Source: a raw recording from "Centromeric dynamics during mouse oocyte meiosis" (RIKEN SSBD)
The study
Confocal time-lapses of mouse oocytes in meiosis, on SUMO, PIAS ligases, Sgo2 and PP2A at centromeres, and on centromeric cohesion. This set uses dominant-negative PIAS tethered to kinetochores through a Rec8 fragment fused to CENP-C. By their names, some fusions carry a cleavable Rec8 fragment and others a non-cleavable one (nc). Rec8 is a meiotic cohesin subunit that separase can cut.

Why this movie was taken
It is one of several raw recordings comparing the two fusions; this oocyte expresses the non-cleavable version, mNeonGreen-PIAS(dn)-Rec8f(nc)-CENP-C. Left: fluorescence, a maximum projection of 10 planes 2.6 µm apart; green is the fusion, magenta is H2B-mCherry (chromosomes). Right: transmitted light, middle plane only. Field 30 µm, 0.119 µm per pixel. 161 frames about 5.86 min apart, 0 to 937.1 min; the meiotic stage at time 0 is not recorded. Two frames are missing and black. Whole-field jumps are probably the microscope re-centring. Images are smoothed, gamma 0.8, with fixed contrast per channel, so a weak channel may show mostly background; bleaching is uncorrected. Projection hides depth, and no printed clock is noted.

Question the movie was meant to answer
With the non-cleavable fusion present, where and when is its signal seen, and how do the chromosomes behave over time? The record states no question; this one is inferred from the construct names.

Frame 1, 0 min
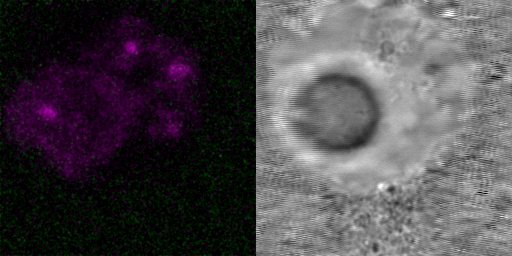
This is a mouse oocyte at the germinal-vesicle stage of prophase I, with its nucleus, the germinal vesicle, intact. An intact nucleus cannot tell us whether the arrest still holds or CDK1 has already begun to rise. In transmitted light, smooth nucleoplasm surrounds a dense nucleolus about 10 µm across and gives way to granular cytoplasm. H2B-mCherry shows decondensed chromatin as a diffuse haze with a few brighter foci, probably chromocentres where pericentromeric heterochromatin clusters; one lies near the nucleolar edge. Much of the haze lies over the nucleolus, but the projection cannot show whether chromatin encloses it, and no individual bivalents can be resolved.

In mouse oocytes generally, CDK1 activation dissolves the envelope, chromosomes condense into bivalents, and a spindle aligns them over several hours. At anaphase I, separase cuts Rec8 along the arms, separating homologues, while Sgo2-PP2A shields centromeric Rec8 so that sister chromatids stay together until meiosis II (PMC5612927).

Here CENP-C should carry dominant-negative PIAS to kinetochores, probably to disturb local SUMO ligase activity. Because the Rec8 linker in this version resists separase, the PIAS should stay tethered even after separase activation; comparison with the cleavable version can test whether releasing it matters. So far mNeonGreen shows only scattered noise and no centromeric foci, so the fusion is either not yet abundant enough or not concentrated enough to detect.

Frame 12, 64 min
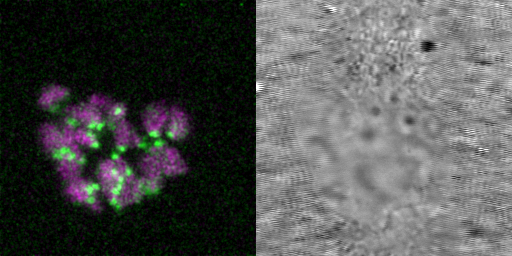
The oocyte has entered prometaphase I. Its germinal vesicle and nucleolus were still intact at 29 min, with the vesicle border creasing, but by 35 min both were gone, leaving pale cytoplasm. CDK1 had therefore probably begun rising by time 0. Condensing chromatin draws the H2B-mCherry haze first into thick, connected strands at 35 min and then into compact bodies, probably bivalents, some still overlapping in projection.

Apart from a faint trace at 35 min, mNeonGreen foci first become clear at 41 min and brighten through 53 min, showing the fusion concentrating at what are probably centromeres, as the CENP-C moiety predicts. Appearance so soon after breakdown suggests that the envelope had kept the fusion out, though rising translation or CDK1-dependent binding could contribute.

Many foci now sit at chromosome ends facing gaps inside the cluster, with arms outward. In mouse oocytes, early chromosomes surround a microtubule ball this way; microtubules are unlabelled here, so that is a guess. No metaphase plate has formed.

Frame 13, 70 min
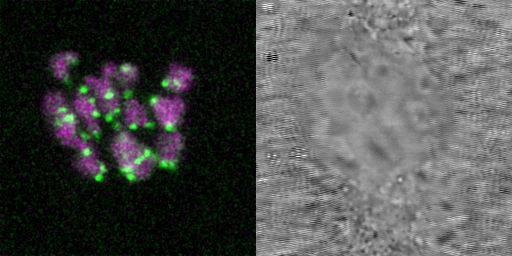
The bivalents are separating from one another and turning within the cluster, an early prometaphase rearrangement. H2B-mCherry now shows more distinct bodies with dark gaps between them, yet the cluster remains about 17 µm across, so chromosomes are being sorted within the same space rather than dispersing. Further condensation probably contributes, along with microtubules pushing arms and moving kinetochores.

Fusion foci are crisper and more separate. Several now sit on the outer edges of the cluster, including its lower border, so the inward-facing arrangement is not uniform across the cluster. One body on the flank carries foci at two well-separated corners, as expected if homologous centromeres of a bivalent are being drawn apart while chiasmata and arm cohesion hold the homologues together. Two overlapping chromosomes could look the same in projection.

No plate or shared axis has emerged, and the spindle is probably not yet organised into two poles.

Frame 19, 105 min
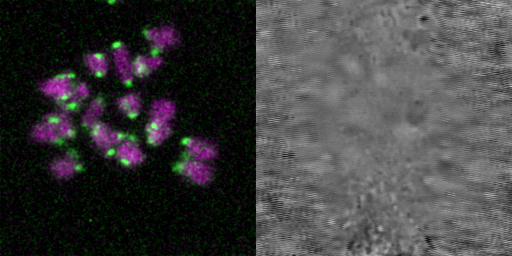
The chromosome cluster is opening outward, now about 22 µm across compared with about 17 µm at 70 min, and gaps have widened between individual H2B-mCherry bodies. Chromosomes do not move uniformly: one breaks away between about 82 and 94 min, covering roughly 4 µm in its first six minutes if I have followed it correctly, and now only a fusion focus shows at the field edge. Because its neighbours do not shift equally, this is not re-centring.

Several peripheral bodies hold their foci inward and their arms outward, including two on one flank and one on the opposite flank. An expanding microtubule ball, with polar ejection forces pushing arms outward, would probably produce this.

One rod carries foci at opposite ends, nearly 5 µm apart, as expected of a bivalent stretched between its homologous centromeres. Without a plate or shared axis, stable bi-orientation remains unproven. The fusion stays concentrated at probable centromeres throughout.

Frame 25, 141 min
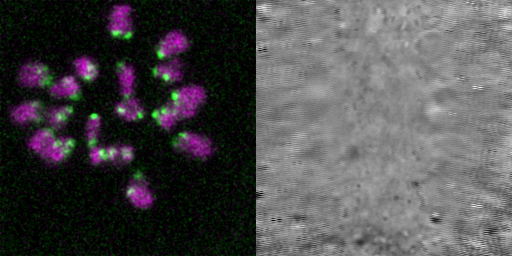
The chromosomes are settling into an open, roughly ring-shaped array, now about 24 µm across, with arms outward and most peripheral fusion foci facing inward. In mouse oocytes generally, early bivalents form a prometaphase belt around the spindle; this is probably that belt, or a microtubule-ball shell flattened by projection.

The chromosome that broke away is returning: its paired foci lead inward, closing about 3 µm relative to its nearest neighbour over 36 min. It was therefore displaced, not lost, and has probably been recaptured. Another body moves outward at the lower border; its focus was outermost at 105 min, but one focus now trails toward the centre, as expected if kinetochores hold on while polar ejection pushes arms.

The rod with foci at opposite ends persists, but its separation falls from nearly 5 to about 4 µm, through relaxation or tilt. A second such rod is now clear inside the ring. Those axes are probably bivalents under tension, though without a plate. The fusion remains at probable centromeres.

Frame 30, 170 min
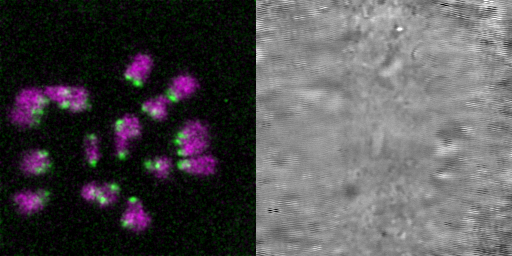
The oocyte remains in prometaphase, rearranging chromosomes within the array without forming a plate. The once-displaced chromosome keeps returning, its paired fusion foci leading, and ends about 2 µm closer to the left inner rod, supporting kinetochore recapture. This mostly accounts for the array shortening from about 24 to 21 µm along that direction while its width stays near 24 µm.

On one flank, inner bodies first merge in projection with the outer row, giving a stack with foci facing inward by 158 min; a gap then opens as its upper members separate from the lower two. Chromosomes are probably sliding sideways over a microtubule ball or belt.

Both inner rods keep foci at opposite ends, about 3 to 4 µm apart, and stay nearly parallel. One passes across a neighbouring body, probably at a different depth. Their persistence suggests sustained tension on homologous centromeres, but two parallel rods do not establish a spindle axis. The fusion remains at probable centromeres.

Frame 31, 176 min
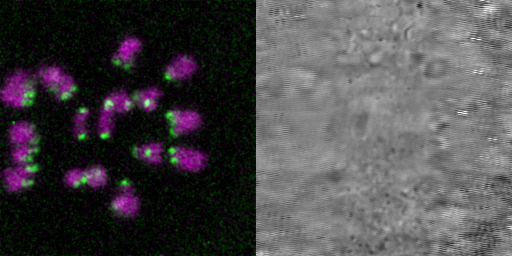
The oocyte stays in prometaphase, but its two inner rods, probably bivalents, are coming into register. After discounting a shift of about 2 µm shared by most chromosomes, the left rod has slid about 1 µm lengthwise and their spacing has narrowed by about half a micrometre, bringing their lower fusion foci level. Each rod still spans 3 to 4 µm between end foci. The body overlapping the right rod has moved or tilted, exposing its shaft and supporting the earlier depth interpretation. Opposing microtubule pulls could align such rods along an emerging spindle axis, but most chromosomes do not share it.

On the left flank, one broad body now appears as two, forming a column of three with foci facing inward; overlapping bivalents probably separated in projection, since homologues coming apart seems unlikely this early. On the opposite flank, two stacked bodies spread to about 4.4 µm between centres. The fusion remains at probable centromeres.

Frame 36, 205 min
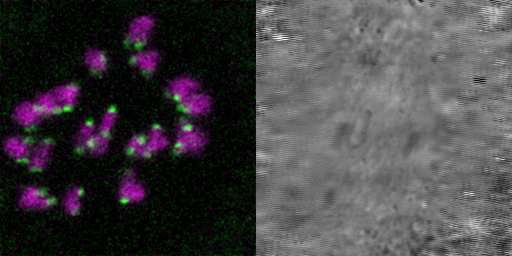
The oocyte remains in prometaphase, but its chromosomes are beginning to share an axis, probably as the spindle becomes bipolar. The two inner rods tilt together between 176 and 182 min and keep leaning the same way. From about 187 min, a left-flank bivalent also carries fusion foci at opposite ends, about 3.6 µm apart and nearly parallel to them. A lower-border chromosome that held its bright focus inward at 176 min gains an outer one by 193 min, consistent with its homologous centromeres being pulled oppositely. This strengthens the case for bi-orientation, although upper chromosomes still point their foci inward and no plate exists.

Exchange between belt and centre continues. One lower chromosome travels about 4 µm in 12 min to the right rod and stays overlapping it, while the body previously crossing that rod's upper end moves outward. Such speed suggests motor-driven transport, perhaps lateral sliding along microtubules. The fusion stays at probable centromeres.

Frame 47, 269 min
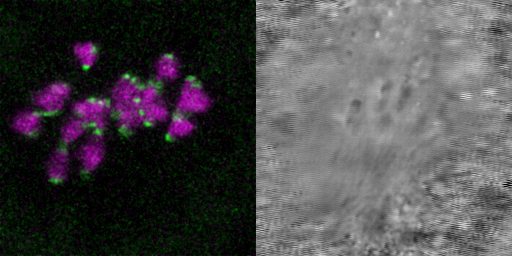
The oocyte is now congressing its chromosomes: the open array has collapsed into a loose, slanted band about 23 µm long, which is not yet a metaphase plate. The fastest change comes between 217 and 234 min, when the two uppermost chromosomes leave the rim and join the band, moving roughly 8 µm if I have followed them correctly. By 234 min several rods, including one about 4.6 µm between end foci, lean the same way across the band. This strengthens the case for bipolar tension on bivalents. Faint streaks in transmitted light on one side of the band run roughly parallel to those rods and are probably spindle fibres.

Three lower chromosomes remain stragglers until 264 min, then reach the band by 269 min, so the last step of their congression takes about six minutes. One upper chromosome still lies outside the band, so alignment is incomplete.

The fusion stays at probable centromeres, with many foci along both faces of the central cluster. No homologues have visibly separated, so the linker's separase resistance is still untested.

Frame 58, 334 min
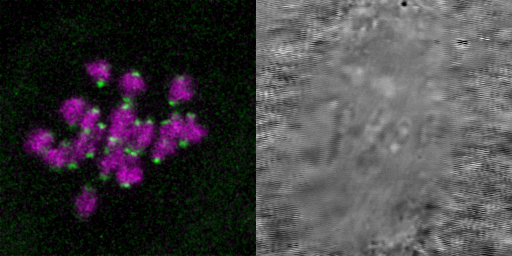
The oocyte fails to hold the alignment it had gained. The band is tightest at 281 min, about 8 µm thick apart from one upper chromosome that never joins it. Chromosomes then spread along the leaning axis: by 305–310 min they form slanted, end-to-end files, with spindle-like streaks running roughly parallel. By 322 min one chromosome breaks from a file's lower end, and by 334 min it is well clear of the band, with three others beyond the opposite face and nearly 19 µm between extremes.

This looks like individual oscillation or unbalanced attachments, not anaphase, because no two sets separate. Several rods still carry fusion foci at opposite ends, 3.5–4.6 µm apart; even one upper off-band body does, so opposing pulls may not be enough to centre it. Spindle elongation could contribute. Whether dominant-negative PIAS weakens alignment needs a control without it. The fusion remains at probable centromeres.

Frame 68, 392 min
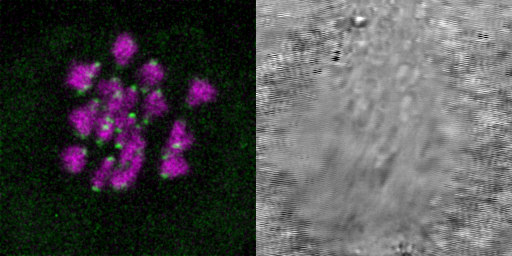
The oocyte remains in prometaphase I with a clearly shared spindle axis, yet its chromosomes keep redistributing along that axis instead of settling at an equator. By 363 min several bivalents lie abreast, with fusion foci on both faces of the group, but by 375 min they have slipped into slanted files; one is four bodies long and spans roughly 16 µm. By 392 min that file has split into upper and lower pairs around a crowded centre, with chromosomes still scattered at the rim.

The chromosome that had left the band's lower end is no longer isolated. It carries foci at both ends by 363 min, about 4.4 µm apart, and overlaps its neighbour by 381 min, suggesting that it gained bipolar attachment.

Streaks parallel to the files support a bipolar spindle, so centring seems weaker than axial tension; unstable attachments or weak equatorial ejection forces are possible causes. About six hours after breakdown, mouse oocytes are often better aligned, but only a control can implicate the PIAS fusion. No homologues have visibly separated.

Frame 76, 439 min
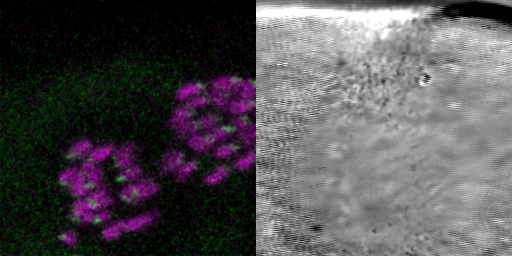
The oocyte has entered anaphase I: between 433 and 439 min its chromosomes part into two sets, about 16 µm between visible centres, although the far set runs out of the field. By 410–422 min bivalents lay nearly parallel, with fusion foci at both ends and some stretched beyond 5 µm, while others remained off-centre. The poor centring I stressed at 392 min therefore did not prevent anaphase, as expected if the checkpoint tolerates misaligned but attached chromosomes. By 433 min the array is widening along the axis and a lower file spans about 13 µm, so separation may already have begun.

Chromosomes and fibre streaks also turn together through roughly 45°, through spindle rotation or oocyte rolling.

Homologue separation implies that separase has cut arm Rec8, yet fusion foci persist on both sets, often at poleward ends in the far one. This fits a separase-resistant tether, though foci look dimmer, perhaps blurred by fast movement. A 7 µm rod still trails the near set, possibly a lagging homologue or overlapping chromosomes.

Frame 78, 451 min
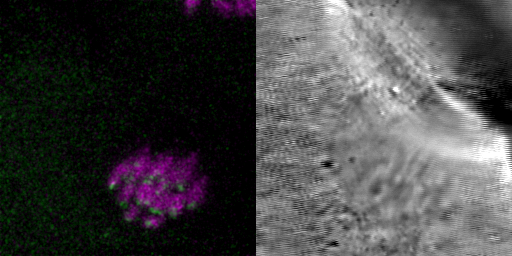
The oocyte is completing homologue separation in anaphase I and probably beginning to extrude its first polar body. The clear gap between the two chromosome sets widens from roughly 2–3 µm to 7 µm by 445 min and 15 µm by 451 min, so this is more than re-centring; an elongating spindle probably drives them apart. The axis between the sets also swings steeply. The far set now lies mostly out of the field, overlapping the area beyond the oocyte edge in transmitted light. That edge bends and gains a second curved border, perhaps a furrow or bulging cortex, though the two views sample different depths.

The near set draws together into a compact mass about 11 by 10 µm, with fibre-like streaks still over it. The long rod has already joined it by 445 min, so it was not a persistent laggard.

Fusion foci remain on the near set, many along its poleward border, as expected when centromeres lead. In three oocytes carrying the cleavable fusion, foci sink close to background in the first quarter hour of anaphase, so their clear persistence here, as in two other non-cleavable oocytes, fits a separase-resistant tether.

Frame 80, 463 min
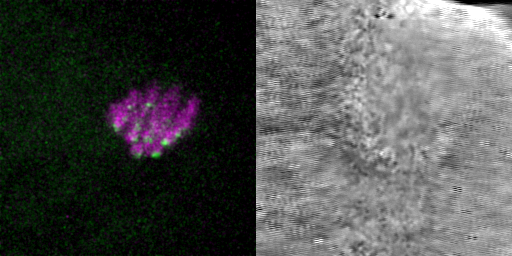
The oocyte is in late anaphase I or telophase I, and the chromosome set left in view keeps its polarised order. At 457 min separate rods show along its edges. By 463 min the rods lie side by side in a slightly tighter mass, about 11 by 9 µm, with arms trailing toward the cortex and the departed set. The set and the oocyte edge shift together by roughly 8 µm or more, so the far set's absence says nothing about polar body completion.

Fusion foci are crisper and brighter than at 451 min and line the poleward border, as expected if kinetochores remain held toward the pole. This supports blur or focus, rather than loss of the fusion, as the main cause of the earlier dimming. Foci at this stage say little about the linker, because the cleavable fusion also shows foci again by telophase, perhaps after fresh loading. Sister centromeres cannot be resolved within foci.

Smooth cytoplasm, flanked by granules, extends from the chromosomes toward the cortex, probably the organelle-poor spindle midzone. No furrow is visible in this plane.

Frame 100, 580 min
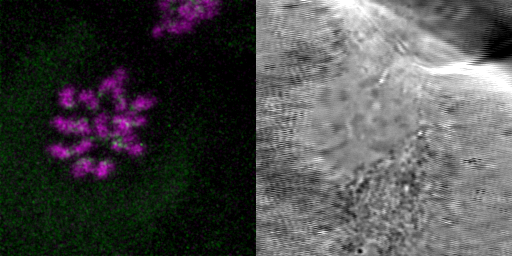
The oocyte has passed from telophase I into meiosis II without visibly rebuilding a nucleus, and is now probably in prometaphase II. Its retained chromosomes pack most tightly at 480–486 min, into a mass about 8.5 by 6.5 µm, and are still a smooth mass at 504 min; by 515 min the mass lengthens and puts out a lobe. By 539 min they have spread into separate bodies about 17 µm across, and they contract to about 13 µm by 562–580 min. In mouse oocytes, CDK1 rises again while chromosomes stay condensed; a reforming spindle probably drives this opening and regathering. Some bodies now lie in roughly parallel rows, but there is no plate.

The departed set reappears beyond a sharply indented oocyte border, supporting polar body formation, although closure of the cytokinetic bridge is unproven.

Poleward fusion foci lose their ordered line as chromosomes scatter, and weaken by roughly a fifth between 521–551 and 562–580 min. Dilution, turnover or bleaching could explain this fading; separase release fits poorly, since bright foci outlasted homologue separation. Fewer than twenty bodies resolve, so overlapping dyads are likely, but sister cohesion cannot be judged.

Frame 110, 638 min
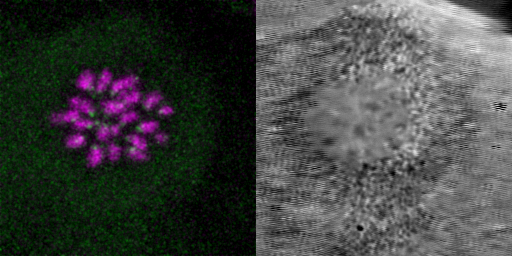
The oocyte is organising its retained chromosomes into a rosette, probably either a prometaphase II array or a metaphase II plate seen face-on; the projection cannot distinguish them. Separate bodies become clear by 609 min and settle into a cluster about 14 by 11 µm, many with arms outward. One left-flank chromosome protrudes through 627 min and is drawn closer by 638 min, suggesting that kinetochore attachments are still adjusting.

About twenty bodies now resolve, as expected for 20 dyads, so there is no sign of widespread premature sister separation, although overlap limits the count.

Fusion foci stay weak but distinct from 592 to 638 min, often at inner chromosome ends, so the fading has levelled off rather than continued to extinction. The small rises and dips probably reflect depth and orientation.

Granular cytoplasm now also lies between the smooth chromosome region and the cortex, enclosing an organelle-poor, probably spindle-filled zone. The departed set slides sideways relative to the retained one and leaves the field, suggesting oocyte rolling or spindle displacement.

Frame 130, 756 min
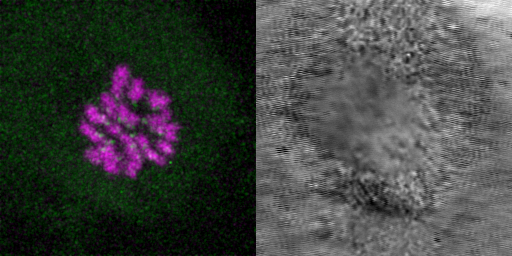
The oocyte is still adjusting its chromosomes in meiosis II, with no anaphase. By 679 min they form an open rosette about 13 µm across, arms outward and many fusion foci pointing inward; two small bodies stand clear on one flank and stretch the array to nearly 17 µm. The smooth zone shows radiating texture then, as if the spindle is viewed nearly end-on. Both small bodies are outlying at 715 min, one with a focus facing inward. At 720–726 min one rejoins while the other drifts up to nearly 4 µm clear of the array; by 738 min neither is distinct. They probably rejoined through kinetochore attachment, so prometaphase II fits that period better than a settled plate.

While isolated, each carries roughly half or less of the H2B-mCherry signal of a typical body, and the two are alike. That fits the two sisters of one dyad parted early, though small or tilted dyads remain possible.

By 756 min the array is about 12 by 13 µm, and many rods lie in parallel slanted rows. The spindle has probably tilted or its chromosomes become better ordered, but no side-on plate appears.

Fusion foci stay distinct through 756 min, over five hours after homologue separation, though well below their prometaphase I strength.

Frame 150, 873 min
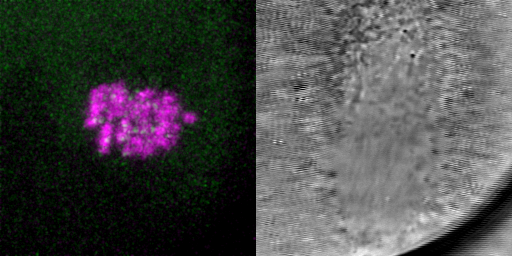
The oocyte has organised its retained chromosomes into a metaphase II-like plate on a bipolar spindle. The rows begin to close up at 773 min. By 797 min they form a slanted band about 14 µm long and 7 µm thick, between two organelle-poor, fibre-streaked half-spindles. Chromosomes and streaks then turn together until the axis is nearly upright at 832 min, so spindle tilt or oocyte rolling, as well as congression, probably turned the open rosette into a side-on plate.

Alignment remains ragged. At 802 min one small body lies about 2.4 µm clear of the band's end; it stays outlying at 808 min and is back by 814 min, so at least one chromosome or chromatid still loses and regains its place. Rods protrude from both faces, and a small body again juts from the rim at 873 min; whether it is the same one, and whether it is a dyad or a single chromatid, are uncertain. The plate broadens to about 9 µm by 861–873 min as the upper half-spindle becomes less distinct, suggesting tilt, poorer alignment or both rather than sister separation.

No anaphase II follows, consistent with the arrest that normally awaits fertilisation. Fusion foci persist within the plate at a steady strength.

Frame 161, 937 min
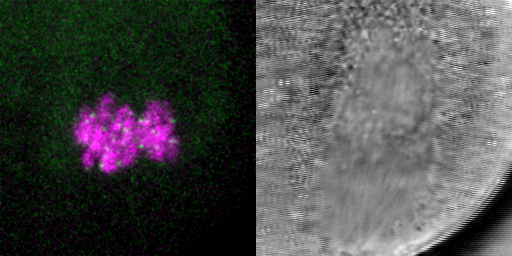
The oocyte holds in metaphase II, with its bipolar spindle maintained but its plate still unsettled. By 914–925 min, fibre streaks lie on both sides of the chromosomes, and the lower half-spindle points toward the nearby cortex. The plate nevertheless remains about 9–10 µm thick, so imperfect alignment probably contributes to its breadth along with any tilt.

A small body lies off the plate's flank toward the cortical pole, clearest at 879 min and still trailing at 884–896 min. It rejoins the edge by 902 min, stands out at 914–920 min and is no longer distinct by 925 min. If it is one chromosome, kinetochore pulls are probably still adjusting its position; whether it is a dyad or a single chromatid stays unresolved. The notch at 931–937 min divides chromosomes sideways, not toward opposite poles, so it is not anaphase II.

Fusion foci persist, some at poleward tips of protruding rods, about eight hours after homologue separation. This shows lasting centromere association but does not test the linker, because oocytes with the cleavable fusion also carry weak foci in meiosis II. Attributing the ragged alignment to PIAS interference would need oocytes without the dominant-negative protein.

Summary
A mouse oocyte builds a spindle without centrosomes, which must bi-orient paired homologues. Separase then splits the homologues but normally spares centromeric cohesion for meiosis II. This oocyte kept its germinal vesicle until 29 min and had lost it by 35 min. Fusion foci marked probable centromeres by 41 min. Bivalents then formed an open prometaphase array, many with centromeres inward and arms outward (170 min), which probably reflects chromosomes arranged around a microtubule ball or belt. A shared axis emerged around 205 min as rods gained foci at opposite ends. Chromosomes gathered into a band, tightest at 281 min, then scattered along the axis (334 min). Homologues nevertheless separated at about 433–439 min, and the departed set later lay beyond an indented border, supporting polar body formation. Retained chromosomes stayed condensed, packed tightest at 480–486 min, spread by 539 min, and formed a ragged metaphase II-like plate from about 797 min. No anaphase II was seen by 937 min.

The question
The movie answers it largely. It shows where and when the fusion is seen: no foci at 0 min, foci from 41 min, persistence through anaphase I (439–463 min), and foci still in the plate at 937 min. Their contrast was highest around 60–200 min, fell by about a third before anaphase and to roughly 40% by meiosis II, then levelled off. In three oocytes with the cleavable fusion, foci sank close to background early in anaphase and were visible again by telophase; here, and in two other non-cleavable oocytes, they stayed clear. That contrast fits a separase-resistant tether, but foci seen later do not, since both versions show them in meiosis II. Chromosome behaviour is also clear: alignment gained and lost (281–334 min), homologue separation, then a ragged meiosis II plate. Whether PIAS interference causes the poor alignment is unanswered: another non-cleavable oocyte held a tighter band before anaphase, a cleavable one was also scattered, and no oocyte without the dominant-negative protein was available. Centromere identity and sister cohesion remain inferred.

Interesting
1. Anaphase I began about 6.7 hours after breakdown, although some bivalents had remained off-centre at 410–422 min. The checkpoint in mouse oocytes responds weakly to a few misaligned bivalents (PMC3898714), or dominant-negative PIAS may weaken it. I am confident of the poor alignment shortly before anaphase, not of its cause. Track Mad2 and securin with kinetochores and spindle poles, alongside controls.

2. Small bodies strayed from the meiosis II array (679–732, 802–808 and 879–920 min). At 679–726 min there were up to two, alike, each with roughly half or less of a typical body's H2B signal, as expected for two sisters of one dyad parted early; small or tilted dyads remain possible. I am sure they strayed, only moderately confident of their identity; about twenty bodies at 638 min argue against widespread sister separation. Chromosome spreads with centromere counts and Sgo2 staining would decide.

3. The mNeonGreen channel shows a cytoplasmic haze that grows from about 300 min, is greatest near 715–760 min and is lower, but still above its early level, at 937 min, while centromere foci are weaker than in prometaphase I. Continued translation or reduced centromere binding could contribute, but so could autofluorescence, depth or bleaching. My confidence in the cause is low. Quantify per-plane intensities against uninjected oocytes, and measure exchange by FRAP.

